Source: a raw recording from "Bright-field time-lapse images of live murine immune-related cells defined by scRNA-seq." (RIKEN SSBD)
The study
The depositors filmed single live mouse cells without labels, then isolated each with an automated cell picker and profiled it by single-cell RNA sequencing, which gave its type. One set covers three cell lines (T cell, leukemia, hematopoietic progenitor); another covers primary blood CD4+ T, CD8+ T and B cells.

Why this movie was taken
It is one of many recordings pairing a cell's appearance over time with its sequenced type, and was not chosen for any event. This cell was assigned to the hematopoietic progenitor line; the three lines were apparently imaged as a mixture (inferred from the file name). Single-plane greyscale bright field, Nikon Ti2-E, 20x; brightness is optical contrast and depends on focus, not a reporter. 30 frames, 1 min apart, 0 to 29 min. The 32 x 32 µm crop was enlarged 4x (0.08 µm per pixel as shown), so fine detail is limited. It appears to be re-centred on the cell in each frame, so travel cannot be measured and surroundings may shift. Any other cell in view is of unknown type. No treatment is recorded; medium, temperature and substrate are unknown.

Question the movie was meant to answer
No specific question is recorded; in general, what do this cell's shape, outline and internal texture look like over 29 min, and do they change?

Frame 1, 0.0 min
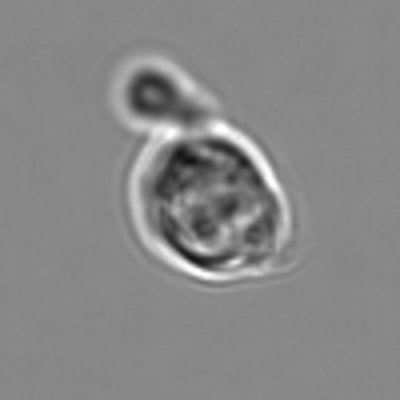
The system is a single live mouse cell assigned by its transcriptome to a hematopoietic progenitor line. Such cells typically have a large nucleus with prominent nucleoli and a thin rim of cytoplasm packed with mitochondria and vesicles. Beneath the membrane, an actomyosin cortex sets the shape: tension rounds the cell, local actin polymerization pushes out thin sheets, and local contraction or weakening of the cortex produces tails or blebs. With no label or recorded treatment, the movie probes only how this balance plays out over 29 minutes.

The cell now looks intact and asymmetric rather than resting as a sphere. Its body is about 12 µm across, with a continuous, sharply refractile edge and a richly textured interior, which argues against gross lysis. Two or three dark patches within a paler, curved boundary are probably nucleoli in the nucleus, though vesicles or focus could look similar. From one pole a narrow neck leads to a rounded knob, and roughly opposite, a faint thin fringe extends beyond the edge, as a flat lamella would. Together these suggest front-rear polarity, with the knob as a uropod-like tail. It could instead be a bleb or an adhering cell fragment; whether it changes with the body will help decide.

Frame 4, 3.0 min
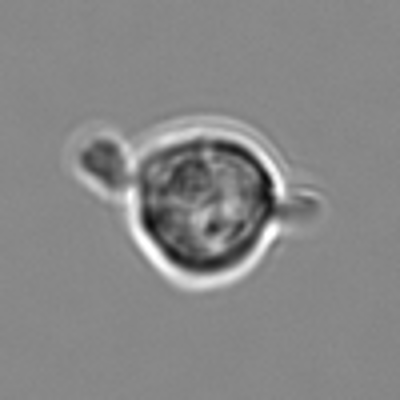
The cell remodels its surface within minutes: its body first stretches toward the knob, then rounds up, keeping a projection at each of two nearly opposite sites. At 1 min the body tapers into the neck, and by 2 min it is rounder while the knob sits on a slender stalk. This coupling favours a knob continuous with the cell over a loosely adhering fragment. Cortical actomyosin tension probably rounds the body, while local actin assembly or pressure-driven outflow keeps the projections extended.

The opposite fringe narrows to a spike flanked by faint parallel lines, and by 3 min is a blunt, roughly 3–4 µm lobe. One thin sheet seen edge-on, folded or tipped could give all three looks, and it stays roughly 145–160° from the knob, so a front-rear arrangement remains possible. Between 2 and 3 min the knob and lobe swing the same way around the body, by about 50° and 35°, suggesting that the whole cell turned, as a weakly attached cell can. Rolling or refocusing could also explain the rearranged interior and the knob's shorter, paler look, so I would not infer retraction or nuclear change.

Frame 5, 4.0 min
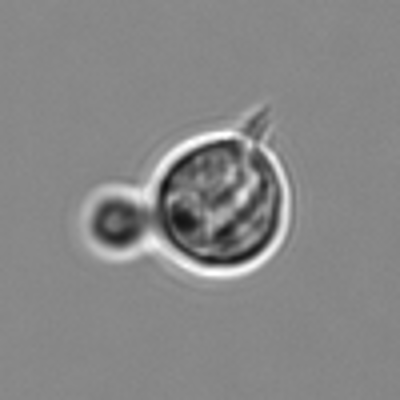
The cell draws its body into a more even round shape while its two projections take on contrasting forms, suggesting that different mechanics shape them. The knob is now a smooth sphere about 4 µm across on a short neck, as expected if internal pressure rounds membrane that the cortex restrains only weakly. Typical blebs in other cells expand and retract within a minute or two, so a knob lasting 4 min is probably a stabilised protrusion held by a constricted neck. The other projection has changed from a blunt lobe to a pointed, streaked tuft roughly 3 µm long, more like actin-bundled spikes or a folded thin sheet.

Both have shifted the same way around the body, again fitting whole-cell turning, but the tuft moved about twice as far. The cell therefore probably also tilted, or the tuft slid or formed anew. Tilting could equally explain the dark patch near the knob and the pale cleft leading inward from the tuft, so neither establishes nuclear reshaping.

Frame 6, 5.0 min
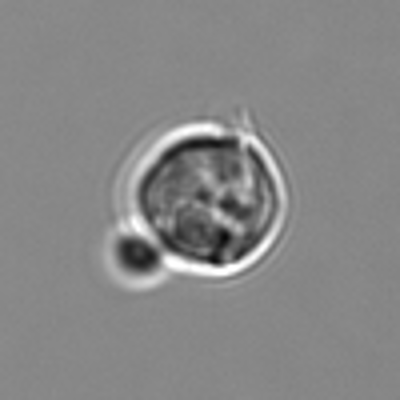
The cell loses its even round outline and holds its knob closer, while the two projections stop moving as a pair. The knob swings about 25° around the body but the tuft only a few degrees, so simple turning in the plane, which I favoured earlier, cannot explain this step. Either the cell tilted out of plane or the knob pivoted at its base. The neck is no longer visible and the knob's centre lies about 1 µm nearer the body. Cortical contraction may have shortened the stalk, but tilting could merely hide it; the knob's darker, more uniform look fits a change in height and need not mean new contents.

The body is now slightly angular, as uneven cortical tension would make it, and the tuft has dwindled to a faint spike, probably by partial retraction or leaving focus. A pale cleft still runs inward from the tuft's base, suggesting a real surface fold there. The rearranged dark patches cannot be followed individually, so nuclear movement remains unresolved.

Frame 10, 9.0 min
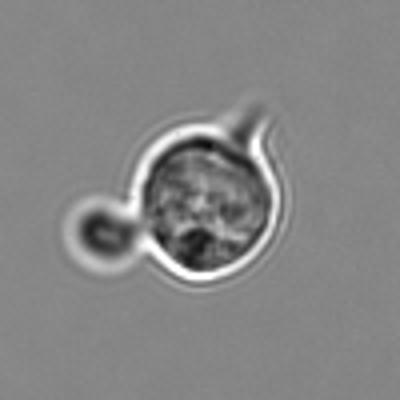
The cell repeatedly reshapes the surface opposite its knob while the knob itself persists, so the two sites are probably maintained differently. At 6 min the faint spike has become a short rod with streaks running inward from its base. By 7 min the rod is gone and that pole tapers, edged by a thin veil, while fine streaks also fan from one flank. At 8 min a broad ruffle-like fold arches over the pole, and by 9 min the body has rounded again, leaving one narrow projection. Changing shape within a minute at the same pole fits actin-driven sheets that extend and fold, although one sheet carried to new angles by rolling could look much the same.

The knob swings one way by about 30°, then back by over 40°, and the opposite pole follows by smaller angles, so partial whole-cell turning continues. By 9 min the knob is elongated and its neck interrupts the body's bright edge, supporting continuous cytoplasm. The reappearing neck makes tilting a likelier explanation than lasting contraction for its loss at 5 min.

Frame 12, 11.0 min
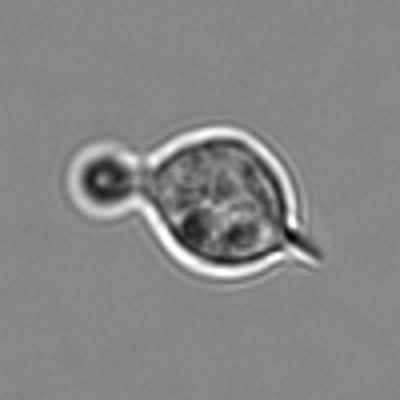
The cell stretches along the line between its two projections, while the thin, probably actin-supported pole moves around the body to face the knob. Round at 9 min, the body is oval by 10 min and lemon-shaped by 11 min, tapering at both ends. The knob is spherical again, and its neck now meets a cone of cytoplasm, further evidence that it belongs to the cell. Uneven cortical tension probably draws the body out.

Both projections swing the same way, but the knob moves about 25-30° and the other roughly 90°, so turning in the plane is insufficient; that protrusion was probably rebuilt beside its old site, or the cell rolled. It is a broad, folded veil at 10 min and a thin spike of similar length, roughly 3–4 µm, at 11 min. One sheet turned edge-on could explain both without new actin growth. Two dark patches stand out again, compatible with nucleoli or vesicles returning to focus.

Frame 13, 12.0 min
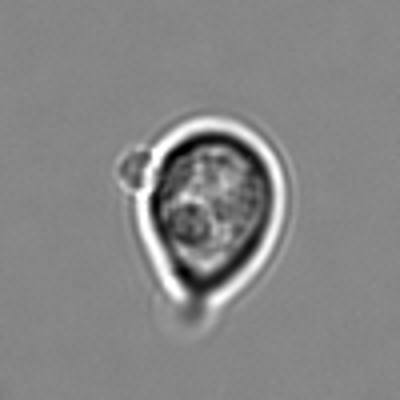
The cell changes from a two-ended lemon to a teardrop within a minute, with its body now about 14 µm long and drawn to one point. Cortical tension probably shapes that taper, but the thicker dark rim and stronger bright edge mean the cell also tilted or changed height, so some of the elongation may be projection.

Which projection is which has become uncertain. A compact, textured lobe about 3 µm across sits against the body near the knob's former site, without a neck. It could be the knob drawn in or foreshortened, with the old spike now at the point. Alternatively, the blurred, rounded projection beyond the tapered tip may be the knob swung out of focus on its cytoplasmic cone, leaving the lobe as the folded veil or a new bleb. I therefore cannot infer knob retraction.

Inside, one round, mottled body lies near an earlier dark patch. It may be a nucleolus, nuclear lobe or vesicle; the second patch is no longer distinct.

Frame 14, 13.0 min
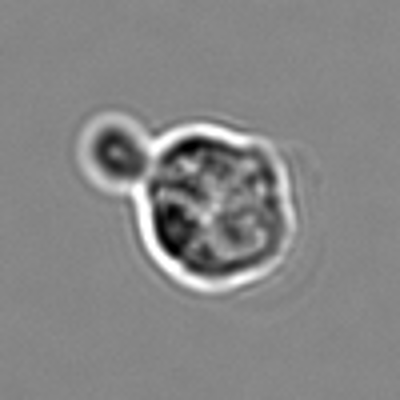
The cell gives up its teardrop point within a minute and returns to a compact, slightly angular body about 12-13 µm across. Cortical tension probably pulls the taper back in, although the thinner, uneven dark rim shows that tilt or height also changed, so part of the shortening may be projection.

The knob, about 4 µm across, now stands out clearly within a few degrees of the 12 min lobe, and its base interrupts the body's bright edge. This favours the lobe having been the foreshortened knob and the vanished point the other projection. Its blurred halo, however, also resembles the earlier tip, so rolling could have carried the knob there.

Opposite the knob, the cell's edge is scalloped, and faint arcs beyond it may mark a thin sheet spread where the point's material went, or only diffraction. A dark patch persists near the round mottled body's former place but has lost its round outline, which refocusing could explain without nuclear reshaping.

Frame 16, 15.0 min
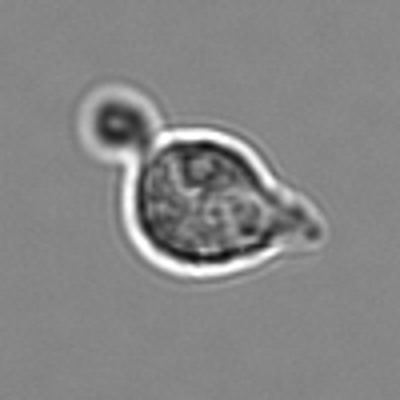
The cell rounds up, then probably rolls over and stretches away from its knob within a minute, so its taper is a recurring shape rather than a one-off. At 14 min the body is nearly circular, with only a faint fold at its margin. By 15 min it tapers into a veil roughly 4 µm long, with a dark ridge and a small dense spot at its tip. Actin assembly may extend and fold this sheet while cortical tension shapes the taper, but rolling must also have helped bring a sheet into profile.

The knob shifts only 10-15° and shows a dark bridge into the body. The veil lies about 70° from the 14 min fold, in the opposite direction, so simple turning in the plane cannot link them. The dark, ring-like patch at 14 min disappears from one side of the knob's axis, and a paler patch with a curved margin appears at nearly the mirror position on the other side. Fold and patch changing sides together fits a roll about an axis through the knob. The paler look would then be the same structure at a new depth, without nuclear reorganisation, though I hold its identity only moderately.

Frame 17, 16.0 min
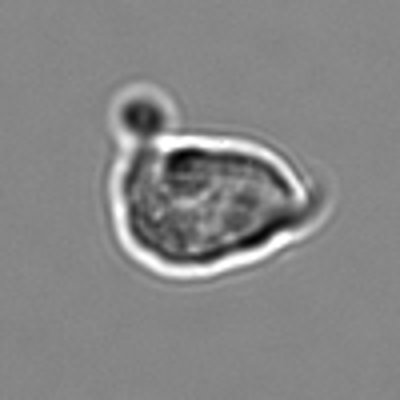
The cell's main body now extends into the taper where only a thin veil stood a minute ago. Its thick, bright-edged part lengthens from about 11 to 14 µm and narrows slightly, as if cytoplasm flowed in behind the actin-rich sheet. The veil's ridge and dense tip spot have given way to a faint, smooth arc beyond the point, probably the sheet spread flatter, though it could be out-of-focus membrane. Tilt could also bring this taper into profile.

The knob and the point each shift about 15°, in opposite senses, so the body bends or tilts rather than simply turning in the plane. The knob looks smaller and more uniformly dark, but focus could do this, so volume loss is not shown. Its neck opens into a paler strip of cytoplasm beside a sharp fold and a dense patch, further evidence that knob and body are continuous.

Two dark patches near the taper may be nucleoli or vesicles; whether the nucleus moved remains open.

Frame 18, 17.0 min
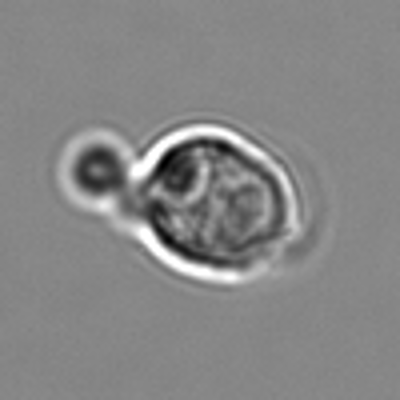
The cell shortens and rounds its body while its knob moves outward on a thicker neck, so the 16 min taper lasted no longer than the earlier ones. The thick body falls from about 14-15 to 12-13 µm, and the point gives way to a blunt pole. Cortical tension probably drew that cytoplasm back, though tilt could also shorten the profile.

The knob swings about 40° around the body, and the veil-bearing pole about 20° in the opposite sense. They now lie nearly opposite each other, so the cell has straightened from its bent posture or rolled, rather than simply turned in the plane. The knob's wider, pale-centred look suggests refocusing, weakening any case for volume loss at 16 min.

The body's edge is broken at the veil's base, where a fold runs inward beneath a broader faint arc, fitting a spread sheet. The dense patch near the neck and its pale boundary shift the same way as the knob, so they are probably one persistent structure, perhaps a vesicle or nuclear lobe.

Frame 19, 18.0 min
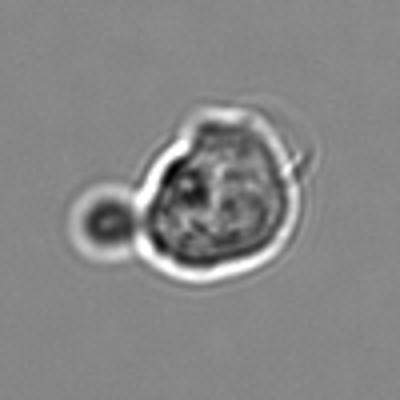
The cell turns nearly as a unit while a broad new bulge rises on its flank, so rotation and local shape change are occurring together. The knob swings about 30° around the body, the veil-bearing pole about 45° in the same sense, and the dense patch with its pale boundary roughly follows. Shared turning of surface and interior fits a weakly attached cell rotating and strengthens the case that this patch is one persistent structure, though its new bright spot could reflect focus or tilt.

The bulge, roughly 6 µm wide and 2-3 µm high, lies between the two projections, where turning alone would have placed smooth edge. Its paler margin meets the body's thick edge at an abrupt notch, as when pressure pushes cytoplasm out through a weaker patch of cortex. A broad actin-driven lobe, or one rolled into view, remains possible.

At the veil, a small forked fold inside a persisting faint arc suggests a crumpled sheet. The knob's neck is shorter and narrower, by contraction or tilt.

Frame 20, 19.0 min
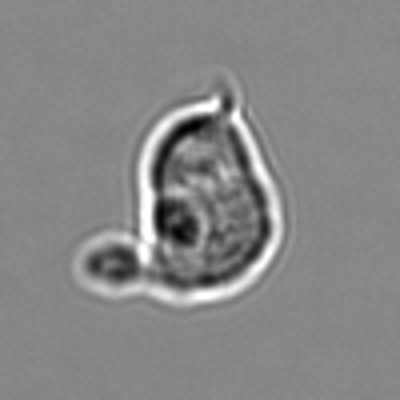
The cell takes back or absorbs its flank bulge within a minute and draws out toward the veil-bearing pole, lengthening the body from about 13 to 15 µm. The notch and pale margin have given way to a smooth, thick-edged shoulder, fitting a short-lived bleb whose cortex re-formed. The bulge's cytoplasm may instead have merged into the new taper, or the cell may have rolled it out of profile.

The knob shifts only about 15° around the body, the dense patch roughly 35° and the veil pole about 60°, all in the same sense. Partial turning therefore continues, but the pole must also have moved relative to the knob or tilted. The crumpled fold is now a small dark gap at the taper's tip under a faint cap, probably the same sheet gathered or seen edge-on.

The knob becomes oval and one side of its outline runs smoothly into the body, again showing continuity. Beside it, the dense patch has a clearer curved boundary, strengthening the case for one persistent structure, still either vesicle or nuclear lobe.

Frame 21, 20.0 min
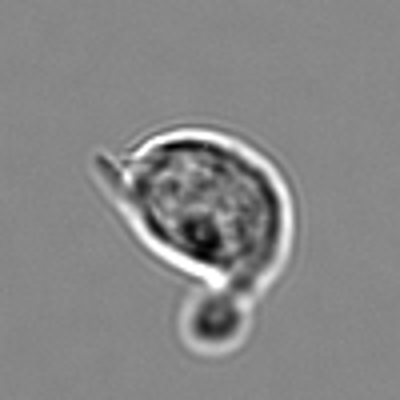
The cell turns largely as one unit and rounds up, carrying its interior along with its surface. The knob swings about 60° around the body, the veil-bearing pole about 75-80° and the dense patch about 40°, all in the same sense. The patch stays beside the flank between knob and veil, strengthening the case for one persistent structure, though its pale-centred, ring-like look still fits either a vesicle or a nuclear lobe. The unequal angles leave room for tilt or some local movement.

The body shortens from about 15 to 13 µm, probably as cortical tension pulls the taper back. The gathered cap at that pole is now a straight, roughly 3 µm rod running on from one flank, with fine streaks at its base. This could be new actin extension, or the same sheet turned edge-on.

The knob is spherical again, and the body narrows into its neck. A small dark bead sits in the neck, perhaps an organelle or a membrane fold; whether anything passes through cannot be told.

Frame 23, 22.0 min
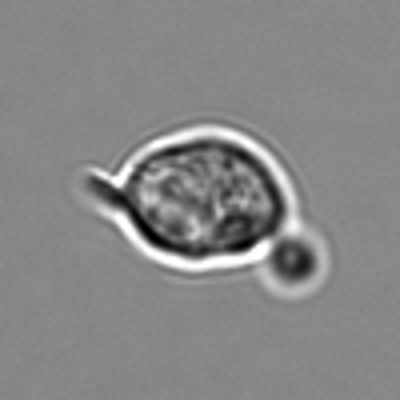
The cell straightens, then turns more nearly as a unit. By 21 min the knob swings about 30° around the body while the rod-bearing pole barely moves, putting the projections almost opposite each other and drawing the body into an oval about 14-15 by 11-12 µm. By 22 min both have swung about 20° in the same sense. The dense patch follows the knob throughout, totalling roughly 50°, so it is probably anchored in the cytoplasm on the knob's side; local bending or tilt must explain the rod's lag.

The rod shrinks to a blunt stub with a dense base, then reappears thicker and over 3 µm long, its dark core continuous with the body's rim. This fits a cytoplasm-filled or tightly folded protrusion better than a simple flat sheet edge-on, although tilt could have foreshortened it at 21 min.

The neck bead merges into a dark bridge and is gone by 22 min, as the knob sits against the body. That could mean a shorter or hidden neck, not proven transport. Clearer rings at 21 min fade again, so nuclear reshaping remains unsupported.

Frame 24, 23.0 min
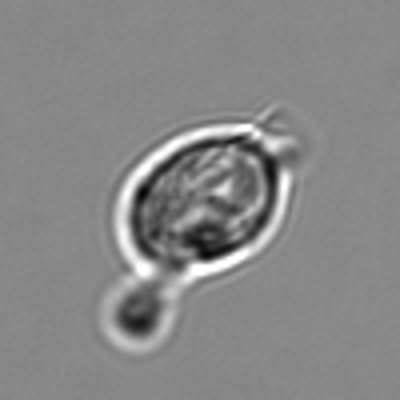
The cell makes its largest one-minute swing so far while keeping a 14 by 11 µm oval body, and it most probably rolled over its knob-to-veil axis as it turned. The knob moves about 85° around the body and the opposite pole about 130° in the same sense, too unequal for turning in the plane. The slight bend between them also reverses, and the dense patch crosses from one side of the knob to the other. A mirror image of the 22 min cell matches the new outline, knob, pole and patch together better than any plain rotation, as expected if the opposite face came round. The patch therefore probably stayed in place within the cytoplasm, and neither slippage nor cortical reshaping is needed.

The thick rod has given way to a faint, folded veil of similar reach. Such a rapid loss of contrast better fits a folded sheet shown from another side or unfolding than a cytoplasm-filled protrusion, though retraction and regrowth remain possible.

The knob's centre lies almost 2 µm farther out, and its neck reappears as a gap in the body's bright edge with a dark bead inside. This again supports continuity, and the earlier loss was probably foreshortening. A pale curved boundary near the veil may be nuclear envelope or a vacuole edge; refocusing could have revealed it.

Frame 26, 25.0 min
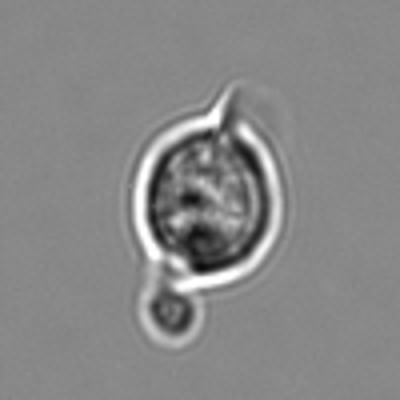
The cell hides its veil within a minute and then shows it again, much as if one thin sheet were folding or tipping out of profile. At 24 min that pole is only a blunt corner with a small gap in its bright edge, and the body is angular, as uneven cortical tension would make it. By 25 min the body is a smoother oval of roughly 14 by 12 µm. A sharp spike about 3 µm long now forms one margin of a broad, faint arc, and a cleft runs inward from its base. Spike and arc appearing together favour a single sheet with a folded or edge-on margin. Retraction at 24 min and actin-driven regrowth remain possible.

From 24 to 25 min the knob and the veil-bearing pole turn the same way, by about 15-20° and 25-35°. The knob looks smaller and ring-like on a side-attached neck, so it probably tilted. The dense patch stays on the knob's side, while a second dark spot sharpens, perhaps a nucleolus or vesicle coming into focus.

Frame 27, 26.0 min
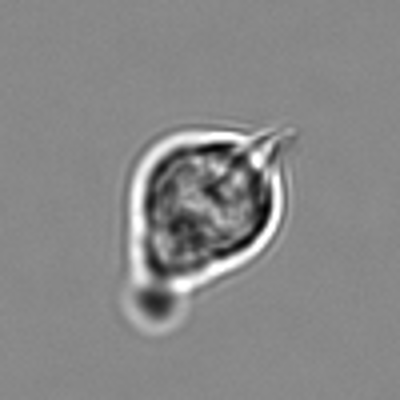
The cell draws its body toward the knob, so the side-attached neck of a minute ago becomes a broad cone of cytoplasm with the knob sitting on its end. The body stays roughly 14 by 11-12 µm, so it was probably reshaped by uneven cortical tension rather than greatly stretched. The bright edge opens at the cone's tip, again supporting continuity. The knob is darker, blurred and has lost its ring, so it probably left focus; its hidden neck need not mean contraction.

At the far pole, the broad arc has closed into two streaks that converge on a tip about 3 µm out, with a bright spot between their bases. This favours one sheet gathering into pleats or turning edge-on, although actin bundling is possible.

The knob turns about 10° and the veil pole about 25-35° in the same sense, so turning continues with some bending or tilt. The dense patch stays near the knob but looks mottled, and the sharper spot is now a chevron nearer the veil, if it is the same structure; this weakens the nucleolus reading.

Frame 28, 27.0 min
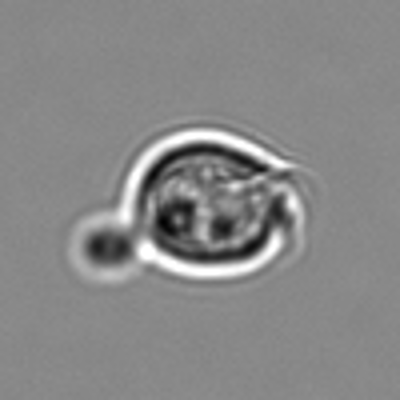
The cell turns largely as one unit and pulls its cytoplasmic cone back from the knob, leaving a smoother oval body of about 14-15 by 12 µm. The knob swings about 40° around the body, the dense patch about 30-35° and the veil-bearing pole about 20-40°, all in the same sense, which fits a weakly attached cell rotating with slight bending or tilt. Cortical tension probably rounded the cone away. The knob stays about 9 µm from the body's centre, and a grey gap in the bright edge still joins them, so retraction of the knob is not shown.

The pleated tip opens again into a spike bordering a faint arc, with a cleft running inward, much as at 25 min. This return fits one sheet repeatedly folding or tipping, but a minute is long enough for actin to rebuild a thin sheet, so regrowth is not excluded.

The dense patch regains a pale-centred ring, and a second dark spot sharpens beside it. Both could be nucleoli or vesicles coming into focus; whether the second is the earlier chevron is unclear.

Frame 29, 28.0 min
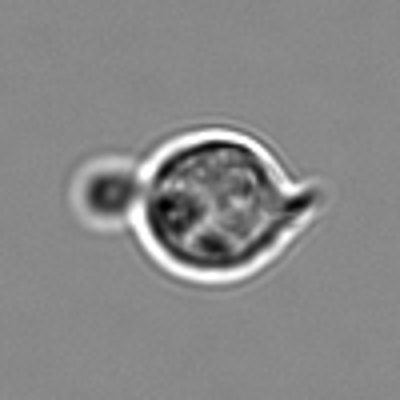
The cell rounds its main body and gathers the opposite pole into a compact beak, so cortical tension probably pulls in the body while the sheet folds up. The rounded part is now about 12 µm across, where the oval was 14-15 by 12 µm, although tilt could shorten its profile too. The spike, faint arc and cleft have given way to a dark-cored point about 3 µm long, flanked by the body's bright edge. This resembles the 22 min rod and fits the same sheet pleated or turned edge-on, but some cytoplasm may fill its base.

The knob swings about 25-30° around the body and the spike margin about 15-20° in the same sense, so partial turning continues. A grey gap in the bright edge still joins knob to body.

Inside, the dense patch turns only about 10°, while the second dark spot moves closer to the rim. Pale, branching boundaries now separate them, as between nuclear lobes or large vesicles; refocusing could have revealed these, so nuclear reshaping is not shown.

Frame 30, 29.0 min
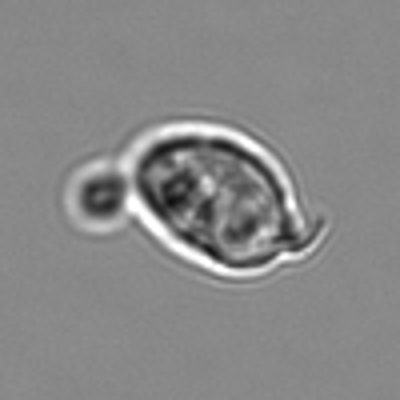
The cell stretches again and pivots against its knob instead of turning as one unit. Its rounded body, about 12 µm across, becomes an oval of roughly 14-15 by 10 µm, probably through uneven cortical tension, with tilt possibly contributing. The veil-bearing pole and dense patch swing about 20-30° together, while the knob moves only about 5° in the opposite sense. The knob therefore probably hinges at its neck, although the grey gap there is now less distinct.

The dark-cored beak thins into a curved whip roughly 3-4 µm long, with a dark wedge at its base. This again favours one pleated sheet unfolding or turning edge-on, without excluding actin remodelling. Dark patches and a pale curved boundary show inside, but whether these mark nucleoli, nuclear lobes or vesicles remains unresolved.

Over 29 minutes the cell kept an apparently intact outline and a persistent knob while its body and opposite pole changed repeatedly, without visible division or lysis.

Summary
This cell appears to balance cortical actomyosin tension, which rounds the body, against two different surface specialisations. One is a knob about 4 µm across, held on a narrow neck. The other is a thin sheet, probably supported by actin, lying within 45° of the knob's opposite pole in about three-quarters of frames. The knob is present at 0 min and still there at 29 min, although its identity was briefly uncertain at 12 min. The body alternates between rounder shapes, about 12-13 µm across, and ovals or tapers of about 14-15 µm (11, 16, 19, 29 min), often within a minute. The sheet appears as a fringe (0 min), spike (11 min), broad arc (17 min), folded veil (23 min) and curved whip (29 min). A flank bulge at 18 min is gone by 19 min, as a short-lived bleb would be. The cell also turns in the plane (20 and 22 min) and rolls: between 22 and 23 min its outline, knob and interior become close to a mirror image, and a similar change of sides is likely from 14 to 15 min. Some apparent reshaping is therefore a change of view. I saw no division or lysis.

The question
The movie answers this partly. Shape and outline are clear: an intact, bright-edged body bearing a lasting knob and a variable thin projection, as at 0, 11, 17, 23 and 29 min. Both change repeatedly, but without a sustained trend; the 29 min cell still resembles the 11 min one in overall plan. Internal texture is coarse and mottled throughout, with dark patches and pale curved boundaries that come and go. A dense patch near the knob could be followed with moderate confidence from 13 min, changing sides when the cell rolls. A single plane cannot fully separate internal rearrangement from tilt or focus, so nuclear change is unresolved. Travel cannot be judged here. Another progenitor-line recording shows a similar lasting knob and a third cell hardly changes at all, so neither the knob nor this activity can be called typical of the line from so few cells.

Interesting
1. The knob far outlasts typical blebs, which expand in 10-30 s and retract in 1-2 min (PMC4632591). It could be a uropod-like tail or a stalled bleb. Continuity with the body is likely (11 and 23 min), and a thin sheet roughly opposite fits the polarity of migrating leukocytes, whose fronts are actin-rich and whose uropods concentrate CD44 and moesin (PMC2794375). Identity remains uncertain without travel or markers. CD44 and phosphorylated ERM staining, with photobleaching of cytosolic GFP in the knob, would help separate these.

2. The opposite projection may be one persistent sheet that folds and tips rather than being rebuilt. Spike and arc together at 25 and 27 min fit this; confidence is low to moderate, because a thin sheet could be rebuilt between frames. Fast 3D imaging with LifeAct and a membrane dye, then Arp2/3 inhibition, would separate folding from actin turnover.

3. Knob, sheet and interior often move together, either turning in the plane (20, 22 and 27 min) or rolling over (23 min), as in a weakly attached cell. At 29 min the knob holds still while sheet and interior swing, suggesting a flexible neck; confidence in that hinge is low because tilt could mimic it. What drives the turning, the cell or the medium, is unknown. Volumetric tracking with a nuclear dye and surface beads, on adhesive and non-adhesive substrates, would test it.

